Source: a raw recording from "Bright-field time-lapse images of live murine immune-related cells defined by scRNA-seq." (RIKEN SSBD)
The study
Single live mouse cells were filmed in bright field, then isolated by an automated cell picker and profiled by single-cell RNA sequencing, which gave each cell its type. One set covers three cell lines (T cell, leukemia, hematopoietic progenitor); the other covers primary blood CD4+ T, CD8+ T and B cells.

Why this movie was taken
It is one of many recordings in a collection linking label-free images to sequencing-defined cell types; it was not chosen for any event and may be uneventful. The cell was typed as the hematopoietic progenitor line; the three lines were apparently imaged as a mixture (inferred from the file name). No treatment or stimulus is recorded; medium, temperature and substrate are unknown. Greyscale transmitted light, Nikon Ti2-E, 20x objective, one focal plane; brightness is optical contrast and depends on focus, not a reporter. 30 frames, 1 min apart, 0 to 29 min. Field 32 x 32 µm, enlarged 4x to 0.08 µm per pixel, fixed contrast, no frames averaged or dropped. The crop appears re-centred on the cell in each frame, so travel across the dish cannot be read.

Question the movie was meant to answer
What do the outline, size, surface and internal texture of this cell look like, and do they change over 29 minutes?

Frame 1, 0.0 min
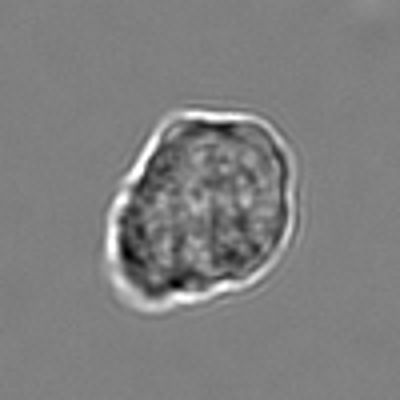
This is a single mouse hematopoietic progenitor-line cell, typed by sequencing after filming. Cells of this kind normally grow in suspension or only loosely attached. A thin actomyosin cortex under the plasma membrane sets the outline: where it contracts evenly the cell rounds up, and where actin polymerises or the membrane detaches from the cortex, the edge bulges into protrusions or blebs. Inside, progenitors typically have a large nucleus and relatively little cytoplasm, packed with mitochondria and vesicles. No stimulus is recorded, so the recording tests how much this cell reshapes itself and rearranges its contents over half an hour at rest.

At the start the cell is intact but not at a round, relaxed equilibrium. It is about 14 by 17 µm, and its cortex is uneven: flattened stretches meet at blunt corners, and one end narrows into a broad lobe set off by shallow indentations on both sides. That lobe could be a protrusion, a retracting tail or a bleb; one frame cannot say. The sharp, continuous border and densely granular interior fit a living cell with an intact membrane, though they do not prove viability. The grains are probably organelles and nuclear texture together, since no nuclear boundary can be traced confidently. Nothing indicates division.

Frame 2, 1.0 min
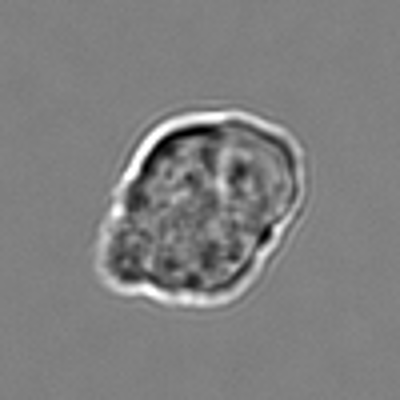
The progenitor is actively remodelling its cortex: one minute is enough to redraw much of its outline. The lobe persists but is narrower and better set off by a notch on each side, while the opposite end bulges outward and the blunt corners between them merge into a smooth arc. A new indentation has formed on the flank near that bulging end. Local actomyosin contraction at the notches, with cytoplasm pushed toward softer cortex, would explain this, though a loosely attached cell rolling slightly could also present a different profile.

The lobe now clearly contains granules. Fresh blebs usually start nearly organelle-free, so this favours a cytoplasm-filled protrusion or a trailing, uropod-like tail; without travel information, front and rear cannot be assigned. The bulging end has a smoother margin and is crossed by a pale ridge beside a dark spot, perhaps a surface or nuclear fold. The grains have rearranged too much to track individually, and a focus change may contribute.

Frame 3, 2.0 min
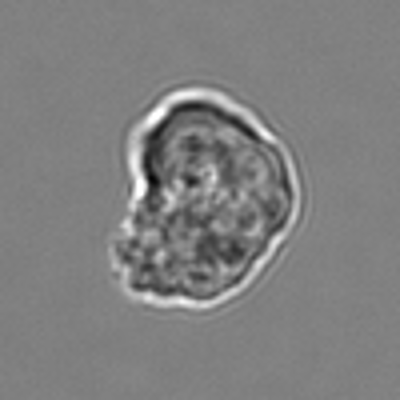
The progenitor has pushed out a new broad dome beside its earlier bulging end, so the site of outward expansion is moving around the cortex. The stretch between the old and new bulges has flattened, and the flank indentation seen at 1 min has opened into a nearly straight edge, so that pinch was short-lived. A smooth, grain-poor band lies just beneath the dome's margin. This suggests either actin-rich cytoplasm that excludes organelles or a broad bleb filling with fluid; the frames cannot separate these.

The granular lobe stays opposite, but its lower notch has smoothed away and its border has become thin and ragged, while the upper notch has deepened into a concavity below the dome. Crumpled membrane on a contracting rear would fit, though that edge may simply lie out of focus. Because the lobe kept its place while the dome formed, simple in-plane rotation is unlikely. The pale ridge is gone, so it was probably a passing fold or focus effect.

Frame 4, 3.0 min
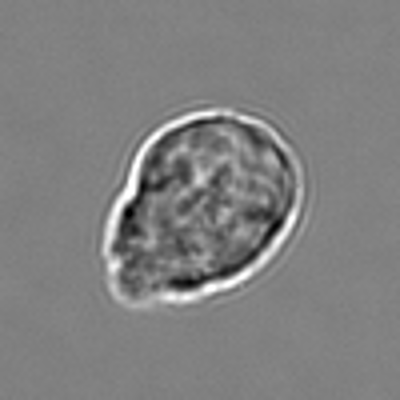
The progenitor has drawn its separate bulges into one smooth, rounded body, so the dome was a transient expansion lasting a minute or two. Its grain-poor margin has narrowed and mottled cytoplasm now lies close to the border. This would fit a bleb whose cortex has reassembled and pulled back, or an actin-rich protrusion that has collapsed; the one-minute interval hides which.

The concavity between dome and lobe has largely filled, leaving a shallow shoulder, as the flank beside the lobe swelled outward behind a smooth edge. Cytoplasm displaced from the retracting dome could have filled it, though a change of tilt or focus may contribute. The lobe itself persists, giving the cell a pear shape with a small cleft and a faint-edged bulb at its tip. Lasting while other bulges come and go, it increasingly resembles a polarised tail, but without travel information that remains a guess. Most of its ragged border has smoothed, so any membrane crumpling there was brief.

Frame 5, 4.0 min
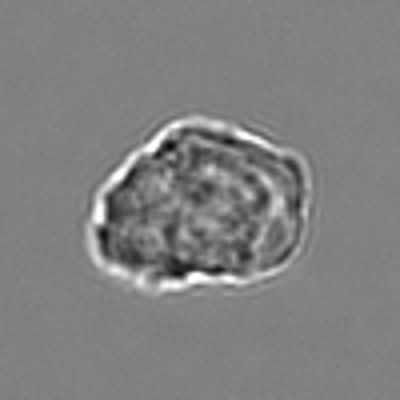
The progenitor has turned its long axis clockwise by about 30 degrees, and a broad, grain-poor cap has cleared at the end opposite the lobe. Allowing for that turn, the new outline nearly matches the old one and length holds at about 18 µm, so the cap opened within the existing profile without visibly lengthening the cell. A pale curved line about 2 µm inside the border separates the cap from the granular interior, and the cap's outer border is thinner and fainter than the rest. A shallow bleb over old cortex could look like this if the body drew back behind it. So would an actin-rich front that excludes organelles, or the edge of the nucleus seen beside clear cytoplasm. The smooth zone continues as a narrow band along the adjoining flank, which suits a spreading front somewhat better than one isolated bleb.

Meanwhile the granular lobe has lost its narrow tip and merged into a wide, blunt end, while the nearby margins have become angular and scalloped, probably from uneven cortical contraction. Contraction there could drive fluid toward the cap. The lobe is therefore less stable than I suggested at 3 min, although whole-cell rotation or rolling probably explains much of the change in its position.

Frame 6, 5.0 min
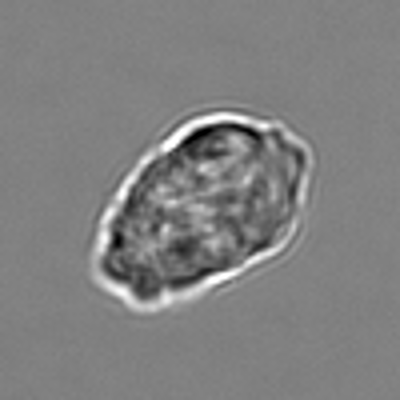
The progenitor has stretched into a longer oval with a more obvious axis, from about 18 to nearly 20 µm long, and slightly narrower. Its scalloped flanks have pulled into smoother, straighter edges, as sideways cortical tension squeezing cytoplasm toward both ends would do. The axis has swung back counterclockwise by about 25 degrees, undoing most of the turn seen at 4 min, so the cell rocks in place and rolling or tilting could contribute to the new profile.

The thin-edged cap persists but is now angular, and the sharp inner arc has broken into fainter curved lines, while the zone around them is still smoother than the rest of the interior. An old cortex disassembling beneath a bleb would fit, as would an actin-rich front folding into ruffles. A fixed nuclear edge now looks less likely as the source of that arc. Beside the cap, the flank has rounded into a smooth shoulder underlain by a dark band.

At the opposite end, a small knob has emerged beside a notch, so the blunt lobe is again being subdivided, probably by local contraction. Overall, the cell's two ends remain different even as their details turn over each minute.

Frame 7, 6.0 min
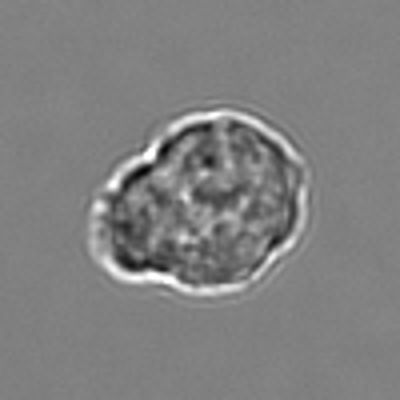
The progenitor has given up its stretched shape, shortening from about 20 to 18 µm and broadening, while its cortex draws in on both flanks. The two indentations lie roughly opposite each other and set off a smaller granular lobe from a large rounded body. A partial actomyosin ring or two local contractions could do this. The pinch is shallow and off-centre, with granules continuous across it, so nothing suggests cytokinesis.

The knob at the lobe's end is gone, so that subdivision lasted under two minutes. In its place the tip carries a faint-edged, grain-poor rim, possibly a small bleb or thin ruffle, though a slightly out-of-focus edge would look similar. At the opposite end, the cap's inner line now lies within about 1 µm of the border, leaving only a narrow crescent outside it. Fine texture has moved up behind that line, but this end is still smoother than the core, so refilling is under way and not complete. That fits a bleb being refilled or a front retracting. Shortening as the cap shrinks suggests cytoplasm moved back into the body, but the axis has also turned clockwise by about 15 degrees, so rolling or tilting could contribute.

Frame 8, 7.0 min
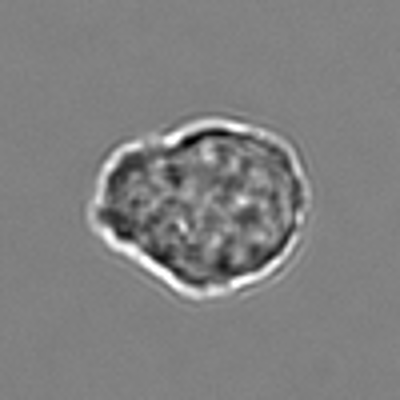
The progenitor has probably turned clockwise in the plane by about 25 degrees, which accounts for most of its new contour: the outline from 6 min, turned that far, nearly overlies the present one. The lobe has swung with it, and the faint-edged stretch of the far end has shifted in the same sense. The grains still cannot be matched well enough to confirm the turn.

What rotation does not explain is one side of the two-sided pinch. That flank has straightened into a slope from body to lobe, while the opposite flank keeps a shallow concavity. Independent patches of cortical contraction explain this better than the partial ring I offered at 6 min, and it further weakens any case for cytokinesis.

The pale rim at the lobe's tip has shrunk to a small, faint corner, and a sharp border now replaces most of it. This would suit a small bleb or ruffle being withdrawn, or an edge returning to focus. At the far end, the cytoplasm behind the narrow crescent is now as granular as the core, so the clear cap of 4 min has essentially been refilled or withdrawn within about three minutes.

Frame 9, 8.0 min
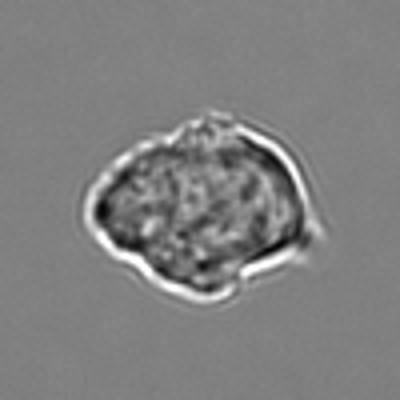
The progenitor has become more angular, drawing the rounded end opposite the lobe into a corner with a short, blurred spike about 1 to 2 µm long. The two margins meeting there are nearly straight, as membrane under tension would be, so the tip could be a retraction fibre held by a weak attachment. A thin ruffle or filopodium partly out of focus would look similar. If it is an anchored tail, the lobe may not be the rear, so my uropod-like reading needs caution.

On the upper flank, the smooth shoulder has given way to a low, ragged, thin-edged mound of fine texture, suggesting ruffling, small blebs or crumpled membrane. A sharp step has also opened on the opposite flank, probably a fold or local contraction. The lobe has broadened into the body as its upper concavity filled. Faint curved lines persist inside the cornered end, but grains cannot be matched, so tilting may contribute.

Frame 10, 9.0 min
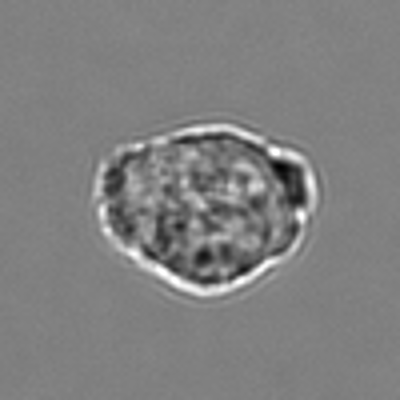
The progenitor has pushed out a grain-poor bulge at the cornered end, about 2-3 µm deep, with a smaller pocket beside it and a sharp notch between them. Smooth, uniform contents behind a curved boundary with the granular body are the best evidence so far for blebbing: membrane would lift off the cortex, cytosol flow in ahead of organelles, and the notch mark where membrane is still attached. An actin-rich front could also exclude organelles, and the inner boundary might partly follow the nucleus.

The blurred spike has gone, so if it was a retraction fibre its anchorage was brief; a withdrawn ruffle fits equally well. The ragged mound and the step on the opposite flank have both smoothed away, and the cell has narrowed from about 15 to 14 µm with little change in length. Tightening flanks could have driven cytosol into the new bulges. The opposite lobe is now a blunt, thin-edged end, no longer a distinct tail, though tilting may contribute.

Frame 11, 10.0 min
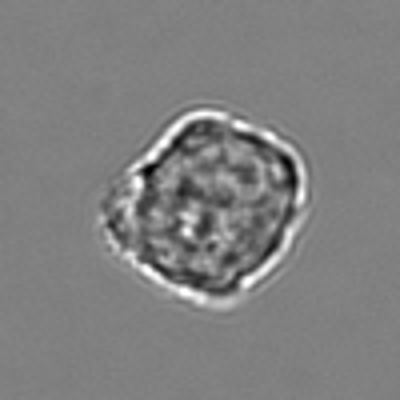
The progenitor has largely taken back the bulges at its cornered end. The deep, grain-poor pocket is now a thin crescent with mottled texture close behind it, and the notch and smaller pocket have merged into a rounded corner and a straight flank. Refilling and retraction within about a minute suit a bleb whose cortex has reassembled and contracted, since blebs in other cells typically last a minute or two; a collapsing actin-rich front remains possible.

The cell has also shortened from about 18 to 16.5 µm and broadened from 14 to 15.5 µm, so the narrowing at 9 min was quickly reversed, although tilting may contribute.

At the opposite end, a ragged, thin-edged lobe is again set off, by a sharp notch on the upper flank and a pale ridge across its base. My view that this tail had been lost was therefore premature. Local contraction probably folds or crumples membrane there, but the lower margin runs on smoothly without a matching pinch. A small, faint rim at the bottom corner may be a new bleb or an out-of-focus edge.

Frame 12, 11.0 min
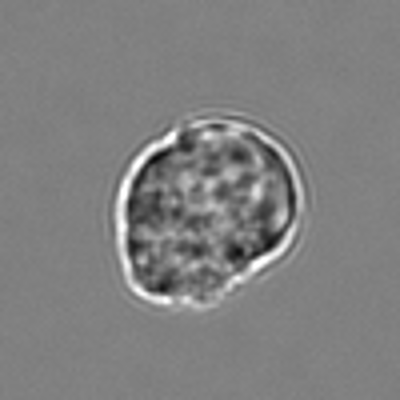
The progenitor has rounded up further by absorbing its ragged lobe: a smooth, sharp margin now runs where the lobe and its notch stood a minute ago. Local cortical contraction could have drawn that cytoplasm back into the body. However, a similar thin, ragged edge now lies at the lower margin, near the faint rim seen at 10 min. Either that rim has developed into a new bleb or ruffle, or the cell has rolled and carried the old lobe round; the grains do not match well enough to decide.

Away from this ragged edge, the upper right margin has swelled into a broad arc over a grain-poor crescent bounded by a broken pale line. A bleb lifting off the old cortex or an organelle-excluding actin front would fit, and the nuclear edge may contribute. A small notch beside a thin-edged blister has opened at the top, probably where membrane remains attached. The flank opposite that notch has straightened, so tension remains uneven.

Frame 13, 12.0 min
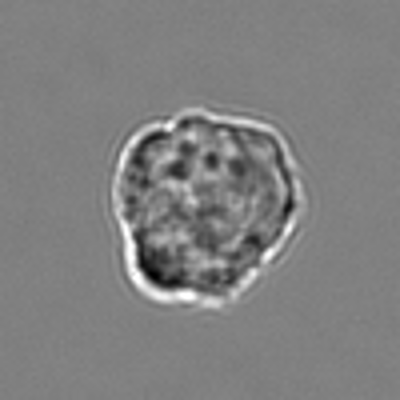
The progenitor has exchanged its smooth, rounded arc for a faceted outline while staying about 15 by 16 µm, so cortical tension is being redistributed without an obvious change in size. The grain-poor end now has straighter margins meeting at blunt corners. Just inside, an oblique dark line cuts off the upper corner, and fainter curved lines lie deeper. Old cortex left behind by successive blebs, or folds in an actin-rich front, could produce these lines; the nuclear edge could account for some of them.

The blister beside the top notch has swelled into a small, distinct dome, which fits membrane bulging next to a still-attached point. A new indentation on the left flank separates a thin-edged bulge above from a dark-lined corner below, probably through local contraction. Most of the ragged lower margin has sharpened, leaving a small pale tip and a nick, so the bleb or ruffle there has subsided without disappearing.

Several discrete dark spots near the top may be vesicles or droplets, although focus or tilt could have revealed them.

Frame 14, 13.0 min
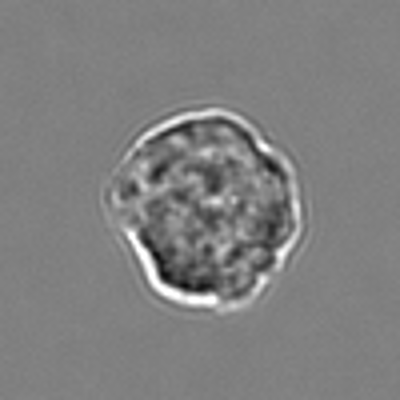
The progenitor has relaxed its faceted upper cortex into a smooth arc, absorbing the small dome and its notch, so that membrane bulge lasted only a minute or two. A shallow new indentation on the upper right flank suggests contraction has shifted there. The grain-poor end has lost most of its curved inner lines but remains the smoothest part of the interior, so organelles have not visibly moved back into it. Old cortex dissolving or folds flattening could remove the lines, though focus could hide them.

On the left, the thin-edged bulge has extended into a blunt point containing dark granules, while the flank below it has straightened. Cortical tension there may be pushing organelle-bearing cytoplasm into softer cortex. At the lower right, the nick has persisted and the pale tip has broadened into a rounded lobe, with a small ring-like profile beside the nick, perhaps a bleb or membrane fold, so this margin remains active. Because the left indentation and this nick stayed in place, simple in-plane rotation is unlikely. Overall size is nearly unchanged.

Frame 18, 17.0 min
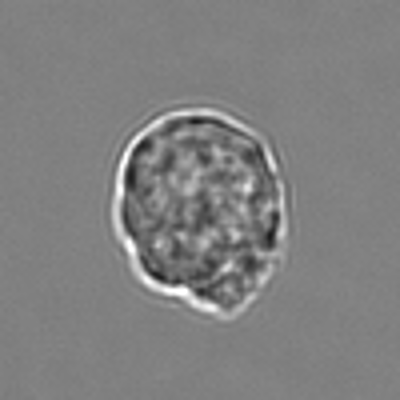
The progenitor first compacted, then set off a granular lobe again. By 14 min it had absorbed the blunt left point, leaving a faceted outline. A small bulge at the top and another on the left were present at 15 min and gone by 16, when the cell was a fairly smooth, compact body of about 14 by 16 µm. In the last minute a thin-edged lobe appeared at the lower right, adding only about half a micrometre to the cell's length. Notches flank the lobe and a pale ridge crosses its base, so local contraction probably folds the cortex there.

The lower right margin was lobed at 13 min and ragged at 14 and 15, but sharp and smooth at 16. A persistent contractile pole could be withdrawing and re-extending, although rolling might simply carry one crumpled patch out of profile and back. The lobe's granular contents favour displaced cytoplasm or folded membrane over a fresh, clear bleb, and the small change in length fits cortex folding in place better than strong extension. The indentations are unequal and the lobe is small, so division still looks unlikely.

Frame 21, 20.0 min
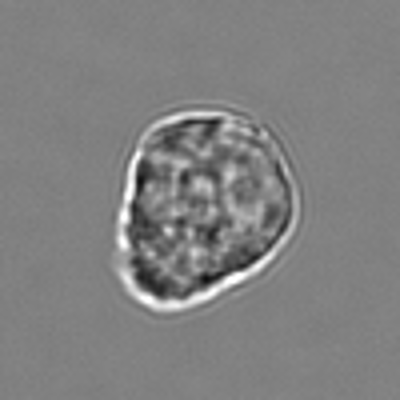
The progenitor has swung its long axis clockwise by about 45 degrees, carrying its crumpled pole from lower right to lower left, while it withdrew the lobe and rebuilt that end as a broad, smooth pole. By 18 min the lobe had shrunk to a small nicked tip. At 19 a shallow, pale cap lay outside a dark inner arc there, and at 20 granular cytoplasm reaches a sharp, rounded border, apart from a short stretch that is still blurred. That order fits membrane lifting off the cortex and then being refilled as the cortex reassembles, although a fold coming into focus could look similar.

Pole and axis moved in the same sense in every minute, as a slow whole-cell turn would produce. However, the right flank bulged into a corner at 18 and has stayed on that side while rounding out, so rigid rotation in the plane cannot be the whole story; a contractile zone shifting around the cortex, or oblique rolling, remains possible. The pole suggested at 17 min therefore persists, but not at a fixed place.

The flank between the pole and the bulge has straightened, probably under cortical tension, and a thin, ragged edge with fine lines has appeared at the upper right, perhaps new ruffling or folding.

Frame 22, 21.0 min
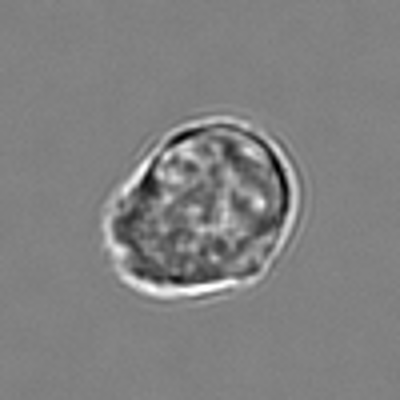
The progenitor has probably turned clockwise in the plane by roughly 25 to 30 degrees, continuing the swing of the previous minutes, while still reshaping its cortex. The left flank has gone from nearly upright to oblique, the lower right flank from oblique to nearly horizontal, and the right bulge may now be the blunt lower right corner. Because these margins shifted in the same sense with little change in overall length, about 17 µm, whole-cell rotation is the better reading of this step. Grains still cannot be matched to confirm it.

Rotation does not explain everything. The ragged upper right edge has not simply been carried round: a smooth arc underlain by a continuous dark band now spans the top and right, as if cortical tension had evened out there, though tilt could sharpen that edge. The blurred patch at the granular pole has become a thin-edged bump above a notch, with an oblique dark line just inside. Local contraction folding the membrane, or a small bleb beside attached cortex, would fit.

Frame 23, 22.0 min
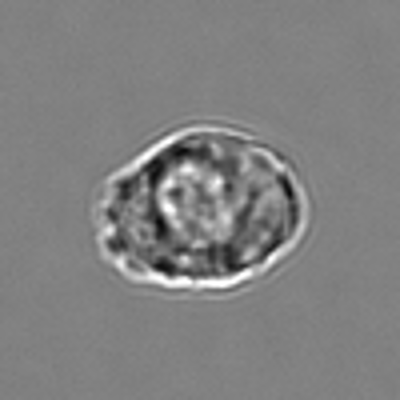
The progenitor has swung its long axis clockwise again, by about 25 degrees, so that it now lies nearly horizontal, while its granular pole crumples. The cell keeps almost the same elongated size, about 13 by 17 µm, so this is a change of orientation and edge, with little squeezing of the body. The upper left flank has turned with the axis, but the lower flank now bends upward toward the right, so local reshaping or tilt must accompany the rotation.

At the granular pole, which has led the swing since about 17 min, the single bump and notch have become several small, thin-edged scallops, as expected if contraction buckled membrane or raised small blebs. On the upper right, the even dark band has broken, and a pale arc lies inside a fainter outer border. A shallow bleb over old cortex or a membrane fold would fit, so the evened-out tension I suggested was brief.

Inside, a rounded, pale-rimmed domain about 6 by 7 µm now stands out. It could be part of the nucleus or a vesicle cluster, perhaps revealed by focus or tilt.

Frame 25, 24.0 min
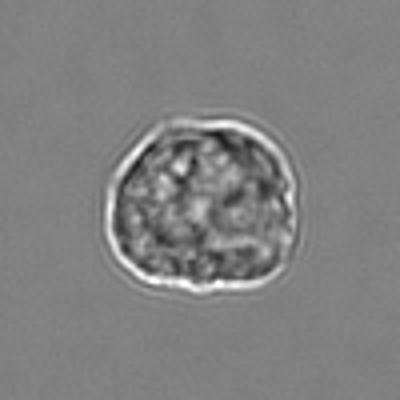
The progenitor has pulled itself back into a compact body, shortening from about 17 to a little under 16 µm and broadening from about 13 to 14.5 µm, while crumpling switched ends. Its clockwise swing has stopped too: the axis held its direction through 23 min, and by 24 the cell is nearly too round to have one. At 23 min the left pole's scallops had gathered into a ragged upper left patch beside a notch, while the right end carried a faint, thin-edged cap outside a thick dark band. By 24 min the left margin is smooth and sharp, the cap is gone, and small nicks break the right border instead.

Cortical tension probably smoothed the old granular pole, while withdrawal of the cap, perhaps a shallow bleb, left slack membrane on the right. Alternatively, the cell rolled and carried the ragged patch round; the grains cannot decide this. The new small bump on the lower margin and shallow dip at the top are not a matched furrow, so nothing suggests division.

The pale-rimmed domain was already gone at 23 min, so it was probably a passing optical section, not a dependable nuclear outline.

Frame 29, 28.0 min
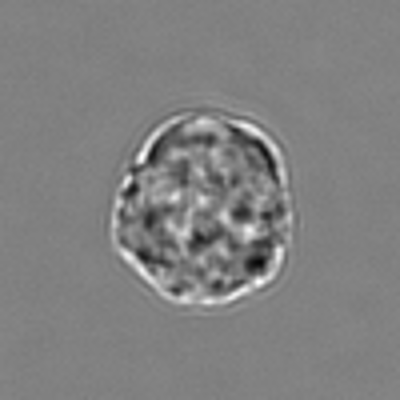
The progenitor has stayed compact, at about 14 by 15.5 µm, and its cortex keeps buckling in small, short-lived features. At 25 min it was a faceted diamond with a blunt right corner, which had smoothed away by 26 as the cell became a narrower oval. At 27 it broadened again, with a small point below a left notch, and a thin-edged lobe beside a nick at the lower right. By 28 the left point and the lower nick had gone. Small patches of cortical contraction, forming and releasing within a minute or so, would explain this better than a lasting front or tail.

The top is now a smooth dome with dark bands beneath its shoulders and a pale, faint-edged apex, perhaps a shallow bleb or a tilted margin. A nick on its left may be the 27 min notch carried about 30 degrees clockwise, and a dark spot on the right may have moved the same way, so some rotation is plausible. The nick has no matching furrow opposite, so division still looks unlikely.

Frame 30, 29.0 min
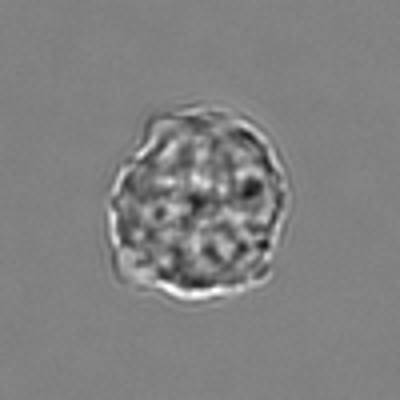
The progenitor is still buckling its cortex as the recording ends, with overall size unchanged at about 14 by 15.5 µm. Its smooth upper dome has broken up: a thin-edged, grain-poor bump now sits on the upper left shoulder, and the left margin is scalloped. A second pale pocket fills out the lower left, where the flank was straight and sharp. Membrane lifting between attached points would produce such shallow blebs, though folds or tilted margins could look similar.

A small counterclockwise turn could have moved the pale apex and the dark spot on the right, but a nick still lies where the left one was at 28 min, and the outline as a whole matches best almost unturned. Local reshaping is therefore the simpler reading of this minute, and the grains do not decide it.

Over 29 minutes, the cell became more compact, covering about a tenth less area in profile by the last ten minutes than in the first ten, while repeatedly forming and absorbing small bulges, lobes and notches. It showed no division or obvious lysis, and no front or tail that lasted.

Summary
The progenitor keeps a living outline under uneven tension. A contractile actomyosin cortex probably tightens in small patches, pushing cytoplasm toward softer regions and releasing within a minute or two; neither actin nor myosin was labelled.

From 0 to about 9 min the cell was elongated, with a granular lobe at one end and, at times, a grain-poor zone at the other, while its axis rocked to and fro by 15 to 30 degrees between frames. It reached nearly 20 µm long at 5 min. A grain-poor cap cleared at 4 min, shrank by 6 and was as granular as the core by about 7; a deeper bulge at 9 min was largely gone by 10. The lobe was set off again at 10 min, absorbed at 11, and smaller lobes returned at 13 and 17 min. From about 16 to 22 min the long axis, with the crumpled pole once it formed, swung steadily clockwise by about 100 degrees. From 24 min the cell stayed compact, ending at about 14 by 15.5 µm with small nicks and pale bumps. Division and obvious lysis were not seen.

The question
Partly answered. Outline and surface are answered clearly: the cell is irregular, with flat stretches, blunt corners, lobes and notches, and it changes every minute (compare 0, 5, 10, 20 and 29 min), though part of that change is turning of the whole outline. Projected size is also readable: about 14 by 17 µm at the start, nearly 20 µm long at 5 min, 14 by 15.5 µm at the end, with about a tenth less area in the last ten minutes than in the first ten. Volume cannot be read, because rolling or flattening would alter the profile. Internal texture is answered only weakly. The interior is densely granular throughout, its grain size does not measurably change, and its pattern is different enough each minute that grains cannot be followed. No nucleus or organelle can be identified, and one focal plane cannot separate organelle movement from tilt. Three other progenitor recordings in the set also redraw their outlines each minute, so restlessness is not peculiar to this cell, but they are smaller in profile and show no clear loss of area.

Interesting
1. Grain-poor zones gave way to granular texture within one to three minutes (4 to 7 and 9 to 10 min). This could be bleb expansion and cortex reassembly; published bleb cycles expand in 10 to 30 s and retract in 1 to 2 min (PMC4632591). The 4 min cap did not lengthen the cell, so the 9 min bulge is the better candidate. Moderately sure of the sequence, less of the mechanism. Film membrane and F-actin markers at seconds resolution, with and without a myosin II inhibitor such as para-nitroblebbistatin.

2. The axis swung about 100 degrees in one direction between 16 and 22 min, with the granular pole moving with it from 17 min. This could be whole-cell rotation on a loose attachment, or a polarity axis migrating round the cortex. Sure of the swing, low confidence in the cause, because the grains cannot be tracked and one bulge did not follow from 18 to 20 min. Label uropod proteins such as phosphorylated ERM together with the nucleus, track the cell in uncropped frames, and image in 3D.

3. The bright border grew thinner and weaker, especially after 22 min, as the profile became smaller; the grains did not coarsen. This could be slow rounding or loss of volume, mild stress from imaging, or a focus drift. Low confidence, and focus is the main rival for the border. Take z-stacks with a volume marker and viability dyes, and vary light exposure.

